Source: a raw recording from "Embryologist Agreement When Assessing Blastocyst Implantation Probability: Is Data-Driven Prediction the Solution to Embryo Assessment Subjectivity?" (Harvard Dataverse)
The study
Recordings of single human IVF embryos were graded for implantation probability by embryologists and by a model, to examine how far embryo assessments agree. There are no treatment or control groups. This embryo's grades and outcome are not given.

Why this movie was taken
It is one recording of many, not chosen for what it shows, and may be uneventful. One living human embryo lies in a round culture microwell of a time-lapse incubator (EmbryoScope-type, inferred); the large ring is the wall of the well. Grey is label-free transmitted light at one focal plane, with no fluorescent marker. There are 466 frames, about 15 min apart with slightly uneven spacing, from 1.0 h to 117.2 h on the instrument's clock (frame 100 = 25.7 h, 200 = 50.7 h, 300 = 75.7 h, 400 = 100.7 h). Clock zero is inferred to be insemination. Pixel size, insemination method and culture conditions are unknown; no stimulus or treatment is recorded. The movie comes from compressed video, shrunk to 360 px, with corner labels blanked, fixed contrast and no registration. Abrupt whole-field changes of position, focus or brightness are probably from the instrument or dish handling.

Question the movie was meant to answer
What visible changes does this embryo go through during culture, and when does each occur?

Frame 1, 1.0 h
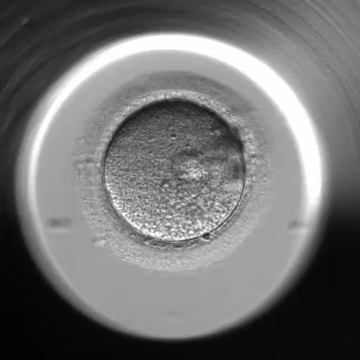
A single human egg, just inseminated, is probably completing meiosis and has not yet formed visible pronuclei. It is one large, undivided cell that almost fills its zona pellucida, the thick, grainy glycoprotein coat around it, leaving very little perivitelline space. The contrast comes from refraction by organelles and membranes. The ooplasm is granular, with a coarser patch off-centre toward one side; this may be an organelle cluster or a mark left by sperm entry or injection, and one frame cannot say which. No polar body is clearly resolved. The cumulus cells are already gone at 1.0 h, which suggests ICSI, although the method is not recorded.

In human zygotes generally, sperm PLCζ triggers calcium oscillations that release the egg from metaphase II arrest. A second polar body is extruded, two pronuclei form and meet, and the first cleavage follows at roughly a day. Early divisions partition the egg's cytoplasm without growth and run on maternal stores until the main wave of embryonic genome activation around the 4- to 8-cell stage. Compaction, cavity formation and separation of trophectoderm from inner cell mass can follow. With no treatment applied, the recording tests how far, and on what schedule, this embryo follows that programme.

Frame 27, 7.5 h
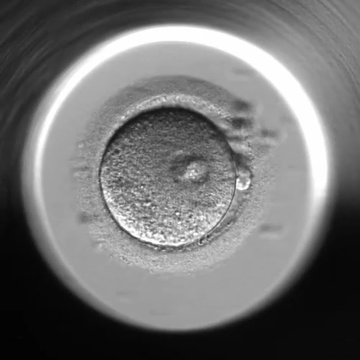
The egg is probably completing meiosis II and beginning to build its pronuclei. A bright patch lies at the egg's edge by about 3 h, and between roughly 4.7 and 5.2 h it emerges outside the oolemma as a small rounded body, which then stays in the perivitelline space. This is most likely the second polar body, set off by an asymmetric spindle at the cortex that discards one chromatid set with little cytoplasm. The first polar body was never clearly resolved, so the order is inferred from timing. The ooplasm also draws slightly away from the zona on that side, widening the space.

A refractile granule drifts obliquely away from the polar body site by about a fifth of the egg's diameter between 3.7 and 5.7 h, then fades before reaching the cortex, consistent with cytoplasmic flow after activation. By 5 to 7 h the coarse central patch has gained a darker rim, and at 7.2–7.5 h a second faint, curved outline appears beside it. Two adjacent pronuclei are probably emerging there, although neither is sharp enough to confirm normal fertilisation. The bright patch itself has been present since 1.0 h, so it is more likely an organelle cluster or refractile material beside them than a nucleus.

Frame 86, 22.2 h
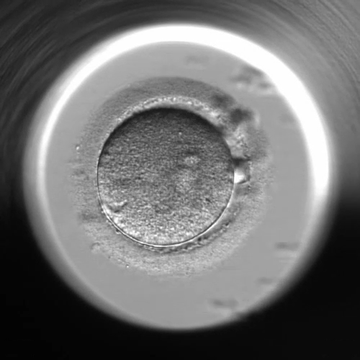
The zygote has completed its pronuclear stage and has probably entered the first mitosis. Two pronuclei are distinct by about 9–10 h and pressed together near the cell centre by 12.5 h, which supports normal two-pronuclear fertilisation. In human zygotes generally, microtubules from the sperm-derived centrosome and dynein bring the pronuclei together.

The pronuclei enlarge to about 15–17 h, presumably importing protein and replicating DNA. Small bodies, probably nucleolar precursors, gather near their shared border, most clearly at 17.2 h. Meanwhile the granular ooplasm withdraws inward, leaving a clear cortical zone, consistent with microtubule-driven movement of mitochondria and other organelles.

Both pronuclei still have outlines at 21.0 h; these soften at 21.2 h and are gone by 21.5 h, leaving faint patches. This implies envelope breakdown within about half an hour, probably triggered by CDK1–cyclin B. Granules spread back into the clear cortex over the same period, so the organelle arrangement has been remodelled. The cell remains undivided at 22.2 h; the spindle itself is not resolved.

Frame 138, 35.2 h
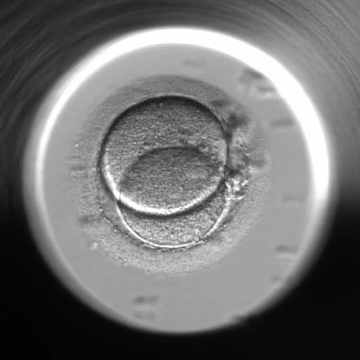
The zygote has completed its first mitosis and cytokinesis, and its two daughter blastomeres now spend the rest of the interval in the second cell cycle. The cell is whole at 24.0 h and two blastomeres are present at 24.2 h, roughly 2.7 h after the pronuclei faded, which supports the earlier inference of mitotic entry. The furrow passed between frames; an actomyosin ring positioned by the anaphase spindle would normally cut the cell.

The blastomeres look similar in size, though they lie partly one above the other. The darker lens between them is their overlap, not a third cell. They shift against each other until about 28.7 h, then hold nearly still, probably settling within the zona as the cortex relaxes and the cells adhere.

A cluster of small refractile bodies appears beside the cleft, near the polar body site, by 28.7 h and persists. It is probably minor cytoplasmic fragmentation, a degenerating polar body, or both. No nucleus is clearly resolved. Roughly 11 h at two cells is ordinary for human embryos (PMC12477988), allowing another round of DNA replication.

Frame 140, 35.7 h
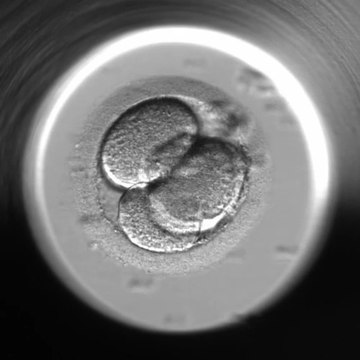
The embryo is leaving the two-cell stage: the upper blastomere enters cytokinesis and separates into two daughters within about half an hour. At 35.5 h this cell is stretched, with a notch on one side and flattening on the other, consistent with early furrowing. By 35.7 h a deep cleft separates two similarly sized daughters. An actomyosin ring positioned by the anaphase spindle probably drives this, though neither is resolved. The speed contrasts with the long preceding interphase.

At least three cells are now present. The lower blastomere has also changed shape: its visible part is narrower, with a new sharp edge beneath the neighbouring daughter. It may be dividing almost in step, with a fourth cell hidden by overlap, or may simply be displaced and deformed. The dark lens within one daughter is probably overlap with a cell beneath, not a nucleus.

The refractile fragments beside the old cleft are no longer distinct, probably covered or pushed aside by the new daughter rather than resorbed.

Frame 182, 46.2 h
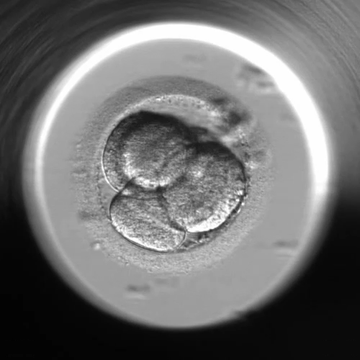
The embryo is probably at four cells after a near-synchronous second cleavage, and spends most of this interval in its third interphase. From about 36.2 to 37.0 h the lower blastomere becomes narrower and a notch separates it from a second contour beneath its right-hand neighbour. This strengthens the earlier suspicion of a hidden fourth cell, dividing within about an hour of its sister, though one focal plane cannot give a firm count. From 39.2 to 46.0 h the blastomeres settle into broader, overlapping contacts and otherwise barely change, as expected while they replicate DNA and use maternal stores.

Between 46.0 and 46.2 h the upper-left blastomere abruptly remodels. Its single smooth outline gives way to a smaller rounded body with a crescent of another cell beside it, and the perivitelline space above widens. So fast a change after hours of stillness favours a division stacked along the viewing axis, beginning the third cleavage round; mitotic rounding, or a shift exposing the hidden cell, is the alternative. No furrow is seen. A bright patch in the right-hand cell persists from about 36.5 h, possibly a vacuole, nucleus or overlap.

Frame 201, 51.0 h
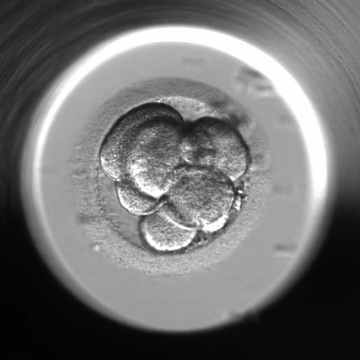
The embryo is passing through its third cleavage, with the blastomeres dividing one after another over about 5 h. The right-hand blastomere goes first in this interval: by 47.0 h a cleft splits it into an upper and a lower body. The paired contours in the upper-left region persist, which favours the earlier idea of a division stacked along the viewing axis over transient rounding.

From 47.7 to 50.2 h the cells mainly shift and resettle. The lower-left blastomere lags, becoming smoother and rounder by 49.5–50.2 h, consistent with mitotic rounding as cortical tension rises and adhesion loosens. By 51.0 h two smaller cells replace it, opening perivitelline space beside them.

About seven contours are now visible, so the embryo probably has seven or eight cells. The stagger probably reflects each blastomere's own cell-cycle timing, around the stage when human embryos generally activate their genome. Refractile fragments reappear at the right margin by 47.0 h, supporting concealment rather than resorption earlier.

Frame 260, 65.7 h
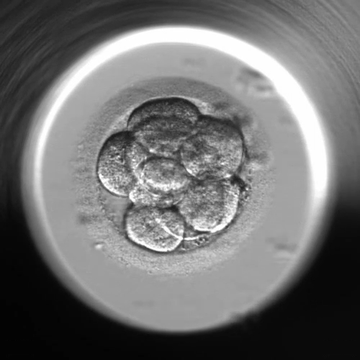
The embryo pauses in interphase, then resumes dividing and reaches roughly nine or ten cells, though overlap prevents a firm count. From 51.0 to 56.0 h the blastomeres mostly settle, with the lower cells flattening into broader contacts, probably through relaxed cortical tension and cadherin adhesion. Between 58.0 and 58.2 h the large upper-left crescent is replaced by separate top and left cells, most likely daughters. From about 59.5 to 60.7 h the large central blastomere also gives way to smaller contours, which resolve by 63.2–65.7 h into a small round cell among neighbours. Actomyosin furrows were probably responsible but were not caught.

The lineage of these two dividers is unsettled. The crescent cell spans almost as much as a four-cell-stage blastomere, so it may be a laggard finishing the third cleavage. The central cell is clearly smaller, and both divide about 12–14 h after the upper-left remodelling at 46.2 h, roughly one ordinary cycle later, which would suit sister cells from a stacked division entering the fourth round.

Cell borders blur around 60.7 h but are distinct again by 65.7 h, so the embryo has not stably compacted. The marginal fragments persist, apparently without major new fragmentation.

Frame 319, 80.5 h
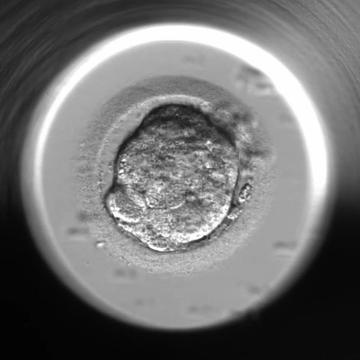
The embryo completes a burst of fourth-cycle cleavages and then compacts into a morula. Little changes until 68.2 h; by 70.7 h the large right-hand blastomere has broken into smaller contours, and by 73.0 h the lower blastomeres have too. The embryo probably has a dozen or more cells, though overlap prevents a count.

From 75.5 h the cells press together: clefts in the outline grow shallow by 78.0 h, and most borders are lost by 80.5 h. The mass also draws away from the zona, most clearly at upper left, so the cells are tightening as a group. Unlike the brief blurring at 60.7 h, this is progressive and changes the outline. In human embryos, compaction is driven mainly by actomyosin tension at cell–medium surfaces, with cadherin holding contacts; outer-cell polarisation, which starts trophectoderm specification, occurs around this stage.

One small lower-left cell still bulges out, either a late joiner or a cell being excluded. The refractile fragments remain outside the mass, and no cavity is visible.

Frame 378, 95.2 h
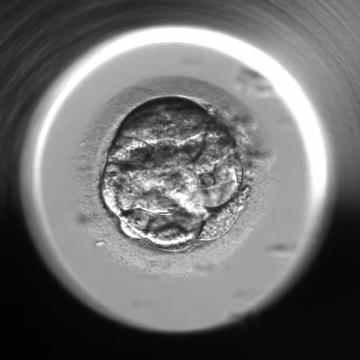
The morula loosens its outline, probably divides at its surface, and then begins to cavitate, becoming an early blastocyst. A large dome bulges abruptly from the top between 81.7 and 82.0 h; from 82.7 h two overlapping rounded contours occupy it, and it is largely flat again by about 84.5 h. A second bulge rises at the upper left around 84.0 h and is gone by 88.0 h. Outer cells rounding for mitosis and then re-flattening would explain this, and the paired contours in the first dome favour a completed division, though no furrow is seen. The earlier lower-left bulge has also merged by 83.0 h, favouring late joining over exclusion.

From about 88.5 h broad clefts divide the mass, and by 90.0 h smooth-edged internal domains stand out. By 95.2 h, clearer regions lie between sharp curved boundaries, and the embryo has widened to close most of the perivitelline space at upper left. Outer cells are probably pumping sodium through Na⁺/K⁺-ATPase behind tight junctions, with water following into several small spaces rather than one clear blastocoel. Vacuoles or cell overlap could explain some contours, including the small ring on the right.

A granular cell or fragment mass at the lower right remains outside the main contour, possibly excluded. No inner cell mass is yet identifiable.

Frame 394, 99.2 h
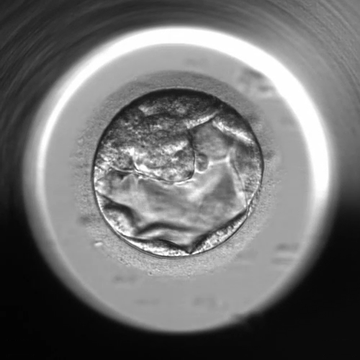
The embryo becomes a true blastocyst as its separate fluid spaces join into one large blastocoel, confirming the earlier suspicion of cavitation. At 96.0–96.5 h two clear pockets, one low and one on the right, are divided by a bright cellular wedge. They are continuous by about 97.2 h, and the cavity then spreads leftward, opening past thin strands by 98.5 h. Continued ion-driven water influx probably inflates the pockets, and pressure may part the cell contacts between them; in mouse embryos, small lumens coarsen into one.

The embryo rounds up and widens by roughly a fifth, closing the perivitelline space against the zona. Its outer cells stretch into a thin wall, as expected of trophectoderm under tension. The granular lower-right cell flattens into this wall, so my suggestion that it was excluded now looks wrong.

A granular mass with a smooth cavity-facing edge gathers above, probably containing the inner cell mass, though overlying trophectoderm could contribute. The small ring persists beside it, perhaps a vesicle or trapped fragment.

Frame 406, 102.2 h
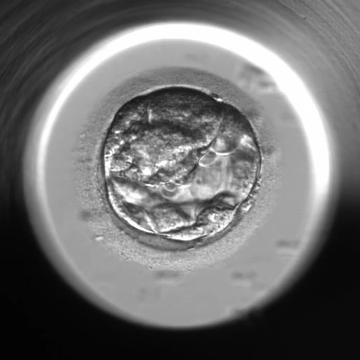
The blastocyst expands, then abruptly collapses, losing much of its blastocoel fluid within about a quarter of an hour. It widens by about 7% and is still full at 101.5 h, consistent with Na⁺/K⁺-ATPase-driven water influx stretching the trophectoderm against the zona. By 101.7 h the lower wall has sprung away, opening a wide perivitelline gap, and the embryo's cross-section falls by about 30% while the well stays fixed. If it is near-spherical, that is roughly two-fifths of its volume, a strong contraction that falls short of the 50% some studies require to call a collapse (PMC6993169). Pumping could not reverse that fast, so a trophectoderm seal probably gave way, perhaps at a dividing cell or under excess pressure, although no breach is visible.

The lower trophectoderm cells, thin while stretched, bulge into the cavity as rounded bodies at 101.7 h, as released tension would allow. By 102.2 h they are flatter and the gap is narrower, suggesting early resealing and refilling, though zona recoil may contribute. Such events followed by re-expansion are common in human blastocysts (PMC10546075).

The granular mass, probably including the inner cell mass, remains above. Refractile bodies reappear outside the wall, consistent with fragments having been squeezed against the zona.

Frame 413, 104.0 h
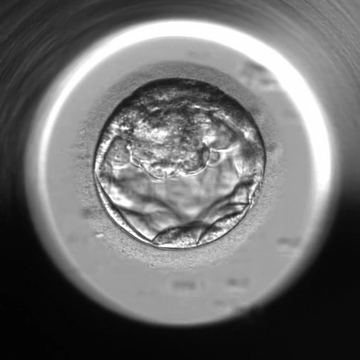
The blastocyst re-expands steadily, which strengthens the earlier suggestion that its trophectoderm had resealed: the wall must hold fluid again for the blastocoel to refill. Its diameter grows by about 9% from 102.2 to 104.0 h. The lower perivitelline gap nearly closes by 103.0 h and the narrow upper one by about 103.5 h. Growth continuing after contact argues against zona recoil as the main cause. Na⁺/K⁺-ATPase-driven water influx is the likely engine, with its gradual pace contrasting with the abrupt leak.

As the wall is stretched again, the trophectoderm cells spread: the crumpled lower ones become shallow, lens-shaped cells with clear borders, and the left wall thins. The granular mass gains a scalloped, cavity-facing edge by 103.0 h, then sits higher as the cavity opens beneath and beside it. This compact, lobed cluster is now a stronger inner cell mass candidate, although overlying trophectoderm may still add to it. Rounded clear bodies beside it could be loosely attached cells or vesicles; the small ring persists among them.

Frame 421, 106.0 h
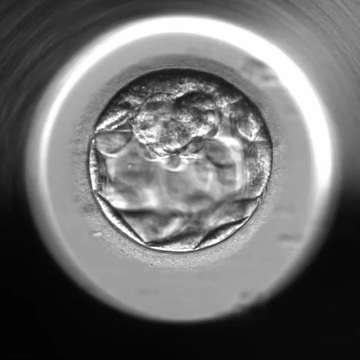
The blastocyst keeps expanding and is now stretching its zona, so the trophectoderm seal is holding against rising pressure. Its diameter grows by about 8%, roughly a quarter in volume if it is near-spherical, with no further collapse. The zona visibly thins, most clearly above, which fits fluid-driven stretching, though enzymatic softening could contribute.

The trophectoderm cells flatten as their wall lengthens: the lowest cell, a thick lens at 104.0 h, is a thin plate by 106.0 h, with borders still anchored to its neighbours. The clear body on the left also looks tethered to the wall by 105.0 h, so it is more likely a trophectoderm cell bulging inward than a free vesicle.

The granular cluster becomes rounder and more sharply bounded, and cavity opens along its right side by 105.7–106.0 h. This strengthens its identity as inner cell mass, probably held together by cell adhesion while the surrounding wall spreads. A small clear bleb hangs from its lower edge at 105.7–106.0 h; whether this is the earlier ring displaced is uncertain.

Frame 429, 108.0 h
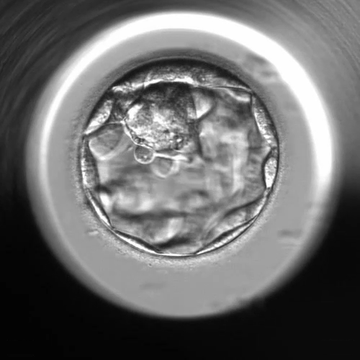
The blastocyst keeps inflating without another collapse, widening by about 7% and further thinning its zona, so the trophectoderm seal still holds as fluid enters. Its wall also appears to gain cells: the long plate at lower left gives way between 106.2 and 106.7 h to two shorter, thicker cells separated by a notch, which flatten again by 108.0 h. This fits a trophectoderm division followed by re-spreading of the daughters, although no furrow was caught, and slight rotation or local contraction could expose a different border. Paired lens-shaped cells also become clear in the right wall.

The probable inner cell mass becomes more compact and sharply set off beneath a clearer upper layer, likely polar trophectoderm, as cavity opens along its right side. A rounded cell there narrows to a wedge by 108.0 h, and thin strands extend from the cluster, probably cell contacts being stretched as the wall moves outward. The clear bleb persists below, joined by a granular one from about 106.7 h; these could be extruded cells, fragments or membrane blebs.

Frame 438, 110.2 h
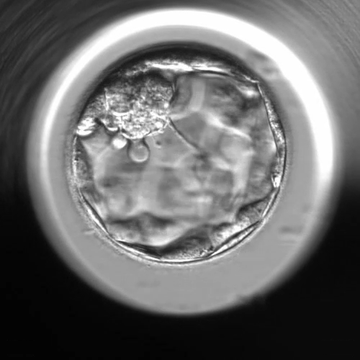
The blastocyst keeps inflating without another collapse. Its diameter grows by about 8–9%, and the zona thins further to a narrow rim, so ion-driven water influx still outpaces any leak. The trophectoderm stretches unevenly: the lens-shaped cells of the right wall flatten markedly, while some lower cells stay thick.

The probable inner cell mass moves toward the left wall and spreads against it by 110.0 h, while neighbouring wall junctions shift much less. It was probably drawn along by its attached polar trophectoderm as cavity opened on its right, though a tilt of the embryo could contribute. The wedge-shaped cell on that side thins to a crescent by 109.0 h, then fades from focus. From its lower corner a strand lengthens between 109.5 and 110.2 h, resembling the cytoplasmic strings known in human blastocysts (PMC10366360); a stretched contact or trophectoderm border is also possible.

The clear bleb hangs from a narrow neck by 110.2 h, so it is more likely attached to the cluster than a free fragment.

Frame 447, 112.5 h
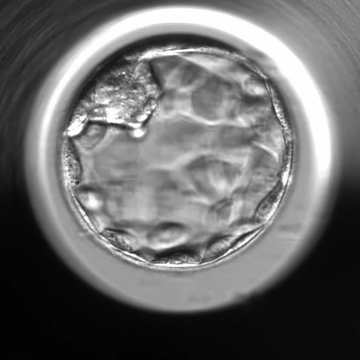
The blastocyst keeps expanding against an already thin zona, widening by roughly 5–6% without a collapse or visible hatching. Fluid pumping therefore still exceeds leakage.

The probable inner cell mass compacts against the upper-left wall: its ragged, blebbed lower border is smoother by 111.2 h and nearly straight by 112.5 h. Surface tension and tighter cell contacts could produce this, as could stretching of the polar trophectoderm to which it is attached. The strand spans the cavity at 110.5 h, is only a short stub on the cluster at 110.7 h and is gone by 111.0 h, which fits detachment and recoil toward the cluster. The necked clear bleb vanishes between 111.0 and 111.2 h, perhaps reabsorbed or shed. The trophectoderm border pattern also shifts between 111.0 and 111.5 h, however, so embryo rotation could have carried either structure out of focus. A bright bleb remains at the cluster's lower edge.

The broad lower trophectoderm cells give way to a row of shorter, lens-shaped ones, and polygonal borders become clearer across the far wall. The epithelium is cohesive and probably still gaining cells, though rotation may have exposed different ones and no furrow is seen.

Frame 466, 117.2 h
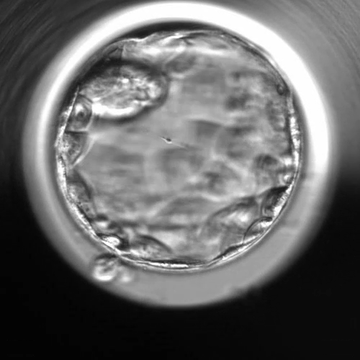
The blastocyst has probably begun hatching through a narrow zona opening. A bright speck is visible outside the lower-left zona at 113.7–114.0 h, roughly doubles in width between 114.2 and 116.2 h as a smooth, clear sphere, then gains granular content from 116.5 h and a second lobe by 117.2 h. Its fixed position beside crowded, thick trophectoderm cells, together with its growth, favours cells or blebs being squeezed out under blastocoel pressure over adhering debris. No connecting neck is resolved; an ICSI needle track could supply the gap, but this is a guess. The embryo still widens by about 6–7% without collapse, but most of this is gained by 114.2 h. Expansion then slows markedly as the outside body grows, so escape of material, some leakage or limited zona stretch may be relieving the pressure.

The probable inner cell mass becomes irregular around 115.0 h, briefly extends a lobe into the cavity, then forms a smooth oval by 117.2 h, probably through adhesion and surface tension. Small clear blebs below it come and go. Two bulging trophectoderm cells become distinct beside it.

From 115.0 h a thin strand with a small nodule is distinct across the cavity, and the nodule shifts toward the cluster. This resembles a cytoplasmic string, along which vesicle-like bodies are reported to travel both ways (PMC10366360), although material on the embryo's surface is possible.

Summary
The embryo first divides inherited egg cytoplasm into smaller cells, then uses adhesion, cortical tension and fluid transport to build a blastocyst. A probable second polar body appeared at about 5 h and two pronuclei by 10 h; their outlines faded between 21.0 and 21.5 h. The zygote divided between 24.0 and 24.2 h. Second cleavages began at 35.5 h, giving probably four cells by 37.0 h. Further divisions were staggered from about 46 to 60 h. More cleavage at about 70–73 h preceded compaction from 75.5 h, with most borders lost by 80.5 h.

Fluid spaces were probable by 95.2 h and joined at about 97–98.5 h. The blastocyst collapsed between 101.5 and 101.7 h, refilled its zona by about 103.5 h and regained its earlier diameter by about 105.7 h. It then expanded without another collapse, presumably because Na⁺/K⁺-ATPase-driven influx exceeded leakage, slowing after about 114.2 h. The trophectoderm spread, the probable inner cell mass compacted against one wall, and the zona thinned. A growing, finally lobed body outside the zona from about 114 h suggests early hatching.

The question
The movie answers the question clearly for the main sequence and partly for the details. One cell (1.0 h) becomes two by 24.2 h, at least three by 35.7 h, a compacted morula by 80.5 h, a cavitating embryo by 95.2 h, and an expanded blastocyst at 106.0 and 117.2 h. Pronuclear fading (21.0–21.5 h), the first division (24.0–24.2 h) and the collapse (101.5–101.7 h) are timed to within about two frames.

Overlap in one focal plane leaves cell counts after three cells uncertain. Spindles and most furrows were not resolved, inner cell mass identity rests on morphology, and hatching remains probable because no neck through the zona is visible. Times depend on the inferred insemination zero.

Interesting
1. The blastocyst lost roughly two-fifths of its volume within a quarter of an hour, took about 4 h to regain its size, and then withstood greater expansion. The volume loss is certain, although it falls below the 50% cut-off some studies use for collapse (PMC6993169); a transient junction failure, perhaps at a dividing cell, is a guess. Imaging membrane and ZO-1 reporters with a fluid tracer in donated embryos could locate the leak.

2. The zona may thin by more than stretching. A rough estimate fits constant zona volume until about 106 h, but by 117.2 h the rim looks thinner than this predicts, near the time the outside body appears. Proteolysis could contribute; confidence is low because the rim is hard to measure. Calibrated z-stacks with and without protease inhibitors would test this, and would show whether the body connects through a breach.

3. Two large blastomeres divided at 58–60.7 h, and their lineage is unclear. The first is nearly as wide as a four-cell-stage blastomere, which suggests a late third cleavage from checkpoint delay, aneuploidy or ordinary asynchrony. The second is smaller, and the roughly 12–14 h since 46.2 h would equally suit sister cells entering the fourth round on time. Confidence in a delay is low. Nuclear imaging with lineage tracing and single-cell sequencing could settle the lineage and link any delay to ploidy and fate.

